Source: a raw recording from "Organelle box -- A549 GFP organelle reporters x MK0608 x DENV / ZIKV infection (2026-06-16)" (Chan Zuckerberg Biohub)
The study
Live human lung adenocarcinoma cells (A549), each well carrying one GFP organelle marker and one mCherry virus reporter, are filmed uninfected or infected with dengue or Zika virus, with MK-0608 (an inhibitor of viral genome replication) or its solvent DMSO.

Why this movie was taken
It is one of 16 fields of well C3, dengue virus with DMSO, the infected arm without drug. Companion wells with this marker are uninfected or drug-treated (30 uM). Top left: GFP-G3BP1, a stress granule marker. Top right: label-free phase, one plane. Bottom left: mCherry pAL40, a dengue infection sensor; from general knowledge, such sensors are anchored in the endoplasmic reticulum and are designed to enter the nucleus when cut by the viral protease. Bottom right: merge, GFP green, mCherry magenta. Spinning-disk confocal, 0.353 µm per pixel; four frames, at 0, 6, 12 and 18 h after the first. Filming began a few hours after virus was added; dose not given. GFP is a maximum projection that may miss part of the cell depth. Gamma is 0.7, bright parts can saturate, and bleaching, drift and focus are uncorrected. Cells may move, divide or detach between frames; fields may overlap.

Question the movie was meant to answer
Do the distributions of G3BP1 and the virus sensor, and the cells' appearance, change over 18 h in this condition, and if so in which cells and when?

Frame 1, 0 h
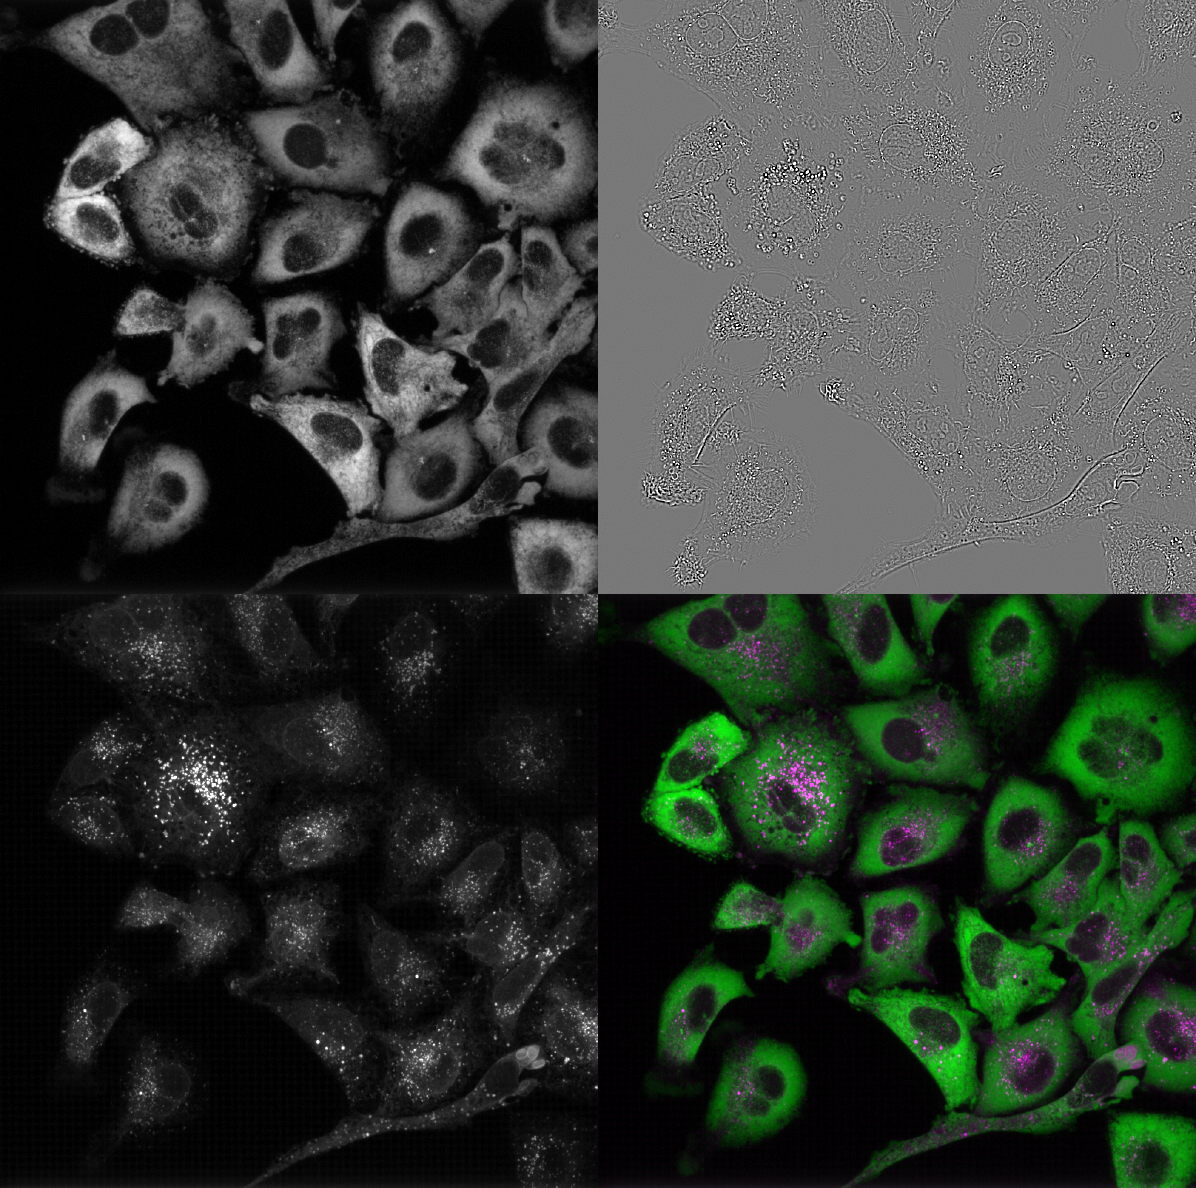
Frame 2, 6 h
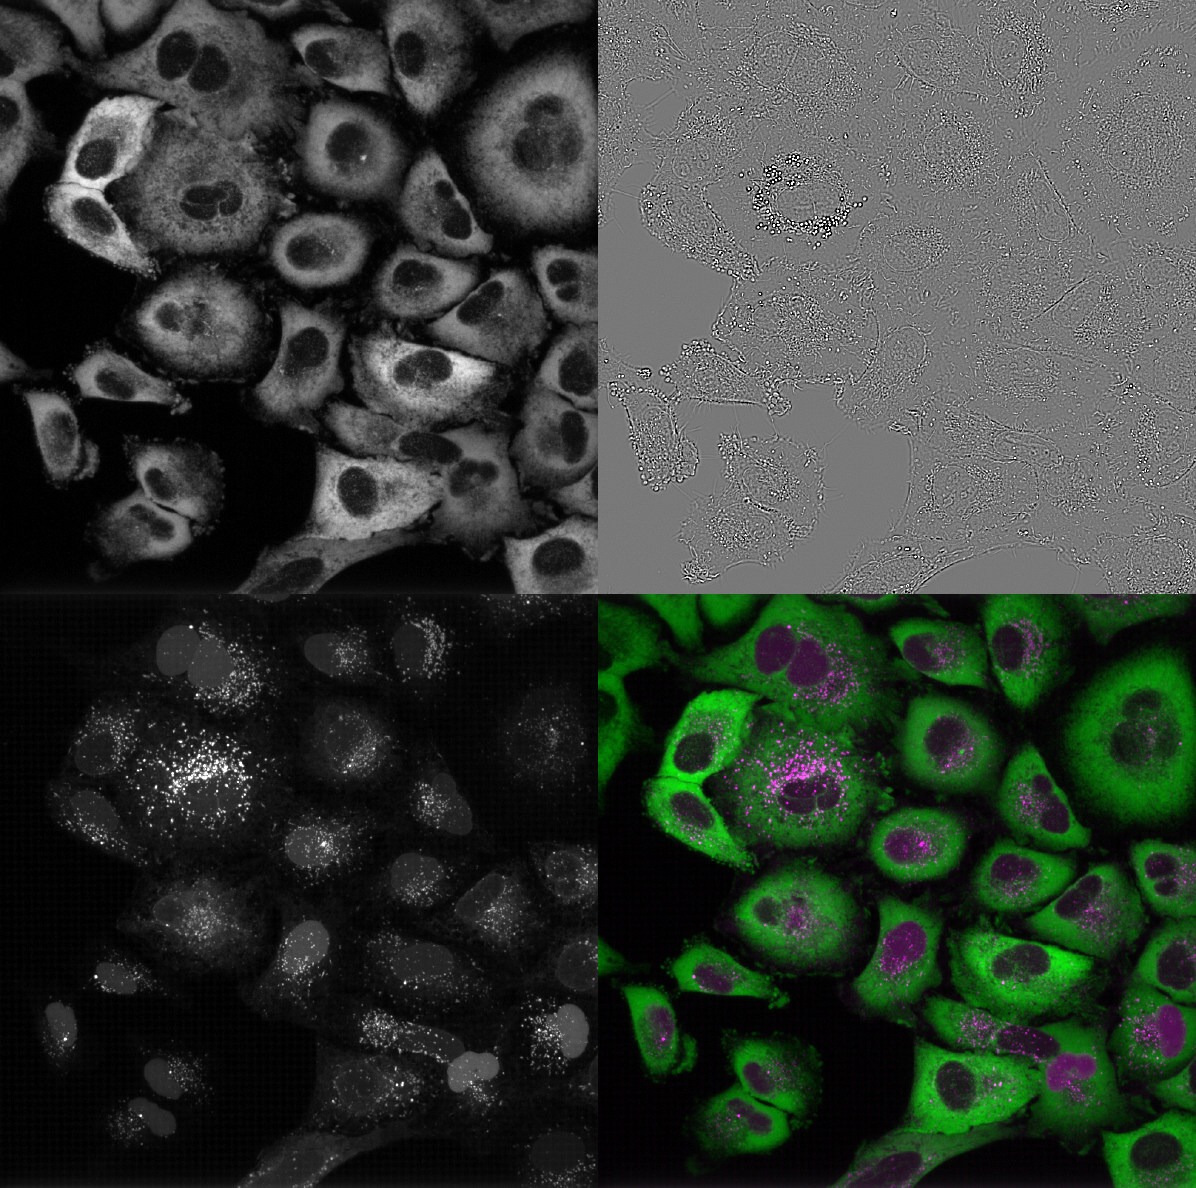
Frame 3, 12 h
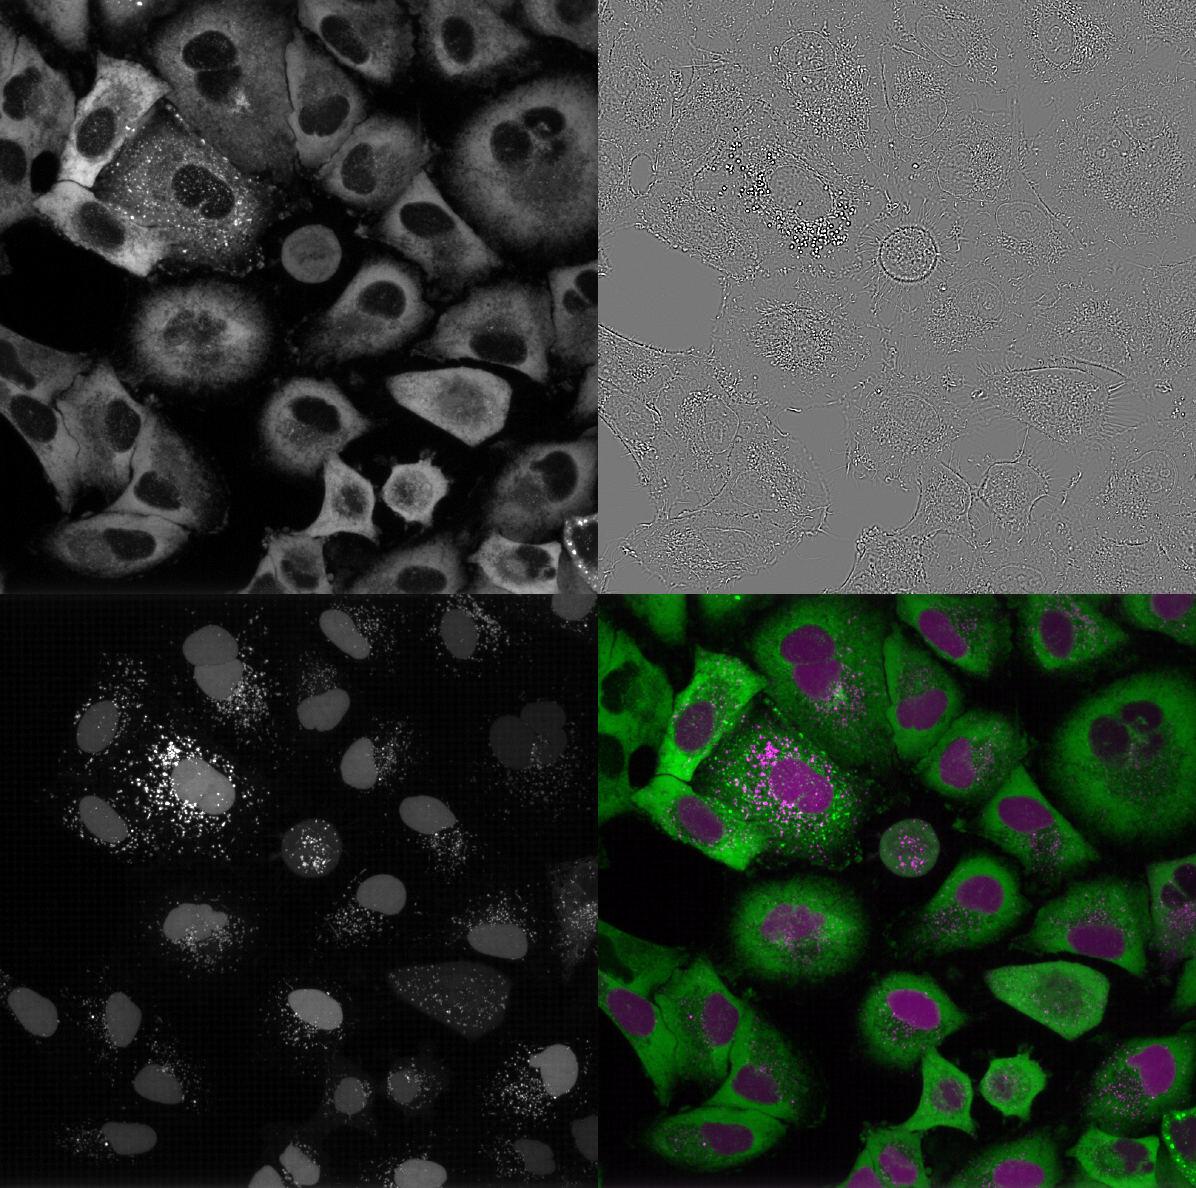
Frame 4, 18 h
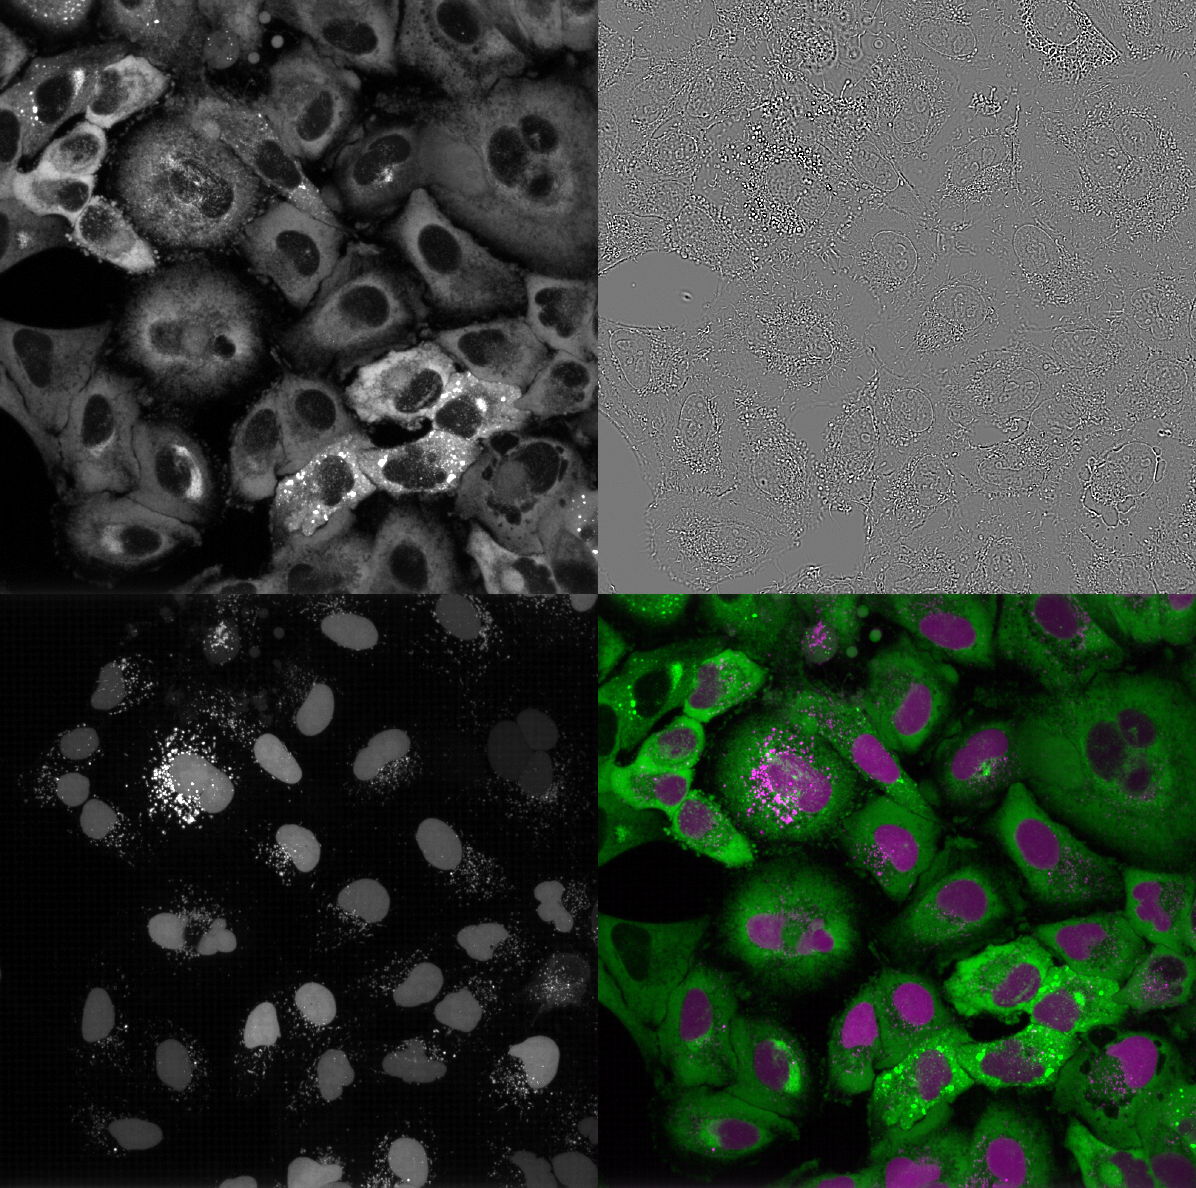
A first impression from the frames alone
G3BP1 foci appear and then largely disperse while the sensor stays nuclear. This cell has smooth G3BP1 and a mostly dark nucleus at 6 h. At 12 h it has many scattered foci and a filled nucleus, and at 18 h it has far fewer foci with the nucleus still filled. The order suggests a reversible stress response around the onset of protease activity, rather than a terminal aggregate. Granules might cycle, or the virus might suppress them after an early host response. Persistent nuclear sensor does not prove that the protease is still active, because released mCherry can outlast it. A change in focus or in the depth captured could explain part of the loss.

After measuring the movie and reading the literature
Transient G3BP1 dots in one dengue-infected cell
In one dengue-infected lung cell, many small dots of the stress protein G3BP1 had appeared by 12 hours and most were gone or fainter by 18 hours while a dengue-activated sensor stayed in the nucleus; of four such cells followed in three fields of one well, three lost most dots and one kept them, and lost image depth could explain part of it.

A large A549 cell in the dengue, DMSO well has bright mCherry vesicles and phase-dark beads that identify it in all four frames. Its GFP-G3BP1 is nearly smooth at 0 and 6 h, full of small scattered foci at 12 h, and has far fewer strong foci at 18 h. Spots above a contrast of 0.5 number 8, 10, 76 and 22. The direction holds at three spot scales. Above 0.3, however, 121 become 87, so many faint spots remain. A reticular perinuclear G3BP1 patch is new at 18 h.

The sensor clearly fills the nucleus at 12 and 18 h, at about 0.32-0.36 by the end. The 6 h value (0.09) is barely above the 0 h range (0.05-0.08), so the order of protease and foci is not settled in this cell. A cell in C3_11 has a filled nucleus and smooth G3BP1 at 6 h, before its foci.

Full-depth stacks, closely spaced frames and a second granule marker are missing and cannot be supplied here. The projection could have produced part of the loss: the cell becomes domed, and a 1 px blur of the 12 h image leaves 25 spots against 22 observed. That blur removes more fine texture than was lost (0.089 against 0.128), and an adjoining cell has crisp foci at 18 h. Uniform blur fits poorly, but missing planes remain possible. I put a real, incomplete reduction at 0.6.

Of four foci-bearing cells followed in three fields of one well, three fell and one did not: 76 to 22, 45 to 15, 16 to 1, and 43 to 50. Field totals do not show a decline, since other cells gain foci (57 to 98 in this movie). Two uninfected movies show at most one clustered spot per frame, though total spot density in one matches an infected field. The drug-treated field also shows some foci.

Cause and identity are untested. The foci may be stress granules, or RNase L-dependent bodies, which wild-type A549 cells form on dsRNA transfection. One rise and fall is not a cycle. The nearest opened paper, PMC5225315, already cites sporadic, oscillating granules in dengue-infected Huh7 cells. What is left is the pairing with a protease sensor in A549, in very few cells, not found in the searches made. This is a modest new case of a known kind.

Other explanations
Loss by depth, shape or focus, 0.4 as main cause of the fall: the GFP projection may omit planes and the cell rounds up. A 1 px blur of the 12 h frame cuts spots >0.5 from 76 to 25 (observed 22) and >0.8 from 32 to 12 (observed 5). Against uniform blur: fine texture would be 0.089 of the median, but is 0.128. Vesicle sharpness in mCherry (0.332 to 0.292) is weak support, as that channel's depth handling is not stated. Missing planes remain open. Identity of the foci, a separate question: RNase L-dependent bodies rather than stress granules, about 0.4; published WT A549 cells form these, not stress granules, on dsRNA transfection; not separable here. Relocation to perinuclear replication membranes as part of the loss, about 0.25: perinuclear patches seen, no viral marker. Bleed-through, <0.05. Wrong cell, <0.03. Imaging or infection-independent stress, about 0.05: no clusters in 2 of 2 uninfected movies, one well.

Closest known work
Nearest opened: PMC5225315 (passages): cites the authors' earlier finding of few, sporadically oscillating stress granules in dengue-infected Huh7 cells, and itself detected no eIF3B granules. Same virus and transient behaviour; differs in cell line and lacks a protease sensor. The cited original, PMC3873964, could not be opened. PMC7008361 (opened): small G3BP1 RNase L-dependent bodies, live imaging, A549 and U-2 OS; RNase L shrinks stress granules; dsRNA transfection, not dengue. PMC10830107 (opened): A549, RLBs versus stress granules, West Nile and Zika. PMC10653888 (opened): DENV4 and Zika in A549, PKR-dependent p-eIF2alpha after 12 h, peak 24 h; no granule dynamics in the passages seen. PMC9640912 (opened): ER-anchored dengue sensor enters nuclei from about 8 h; no G3BP1 in the passages seen. PMC6613768 (opened): Zika, G3BP1 in replication complexes. PMC11234502 and PMC8976915: abstracts only. Left as new: only the same-cell pairing of sensor and G3BP1 over time in A549 with dengue.

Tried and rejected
The first spot count used polygons that reached the thin rim and misplaced nuclei, giving 119 spots at contrast >0.2 at 0 h; replaced by interior polygons. The automatic count of sensor-positive nuclei was discarded: it returned 44 objects in uninfected A3_5, where the mCherry view shows ER and vesicles rather than filled nuclei. Folder other6 was present but not opened by me; its counts are not used. Whole-field spot totals do not separate C3_7 from uninfected A3_5, where single bright dots occur. My first statement that sensor entry before foci was shown in the main cell was withdrawn: the 6 h rise is too small.

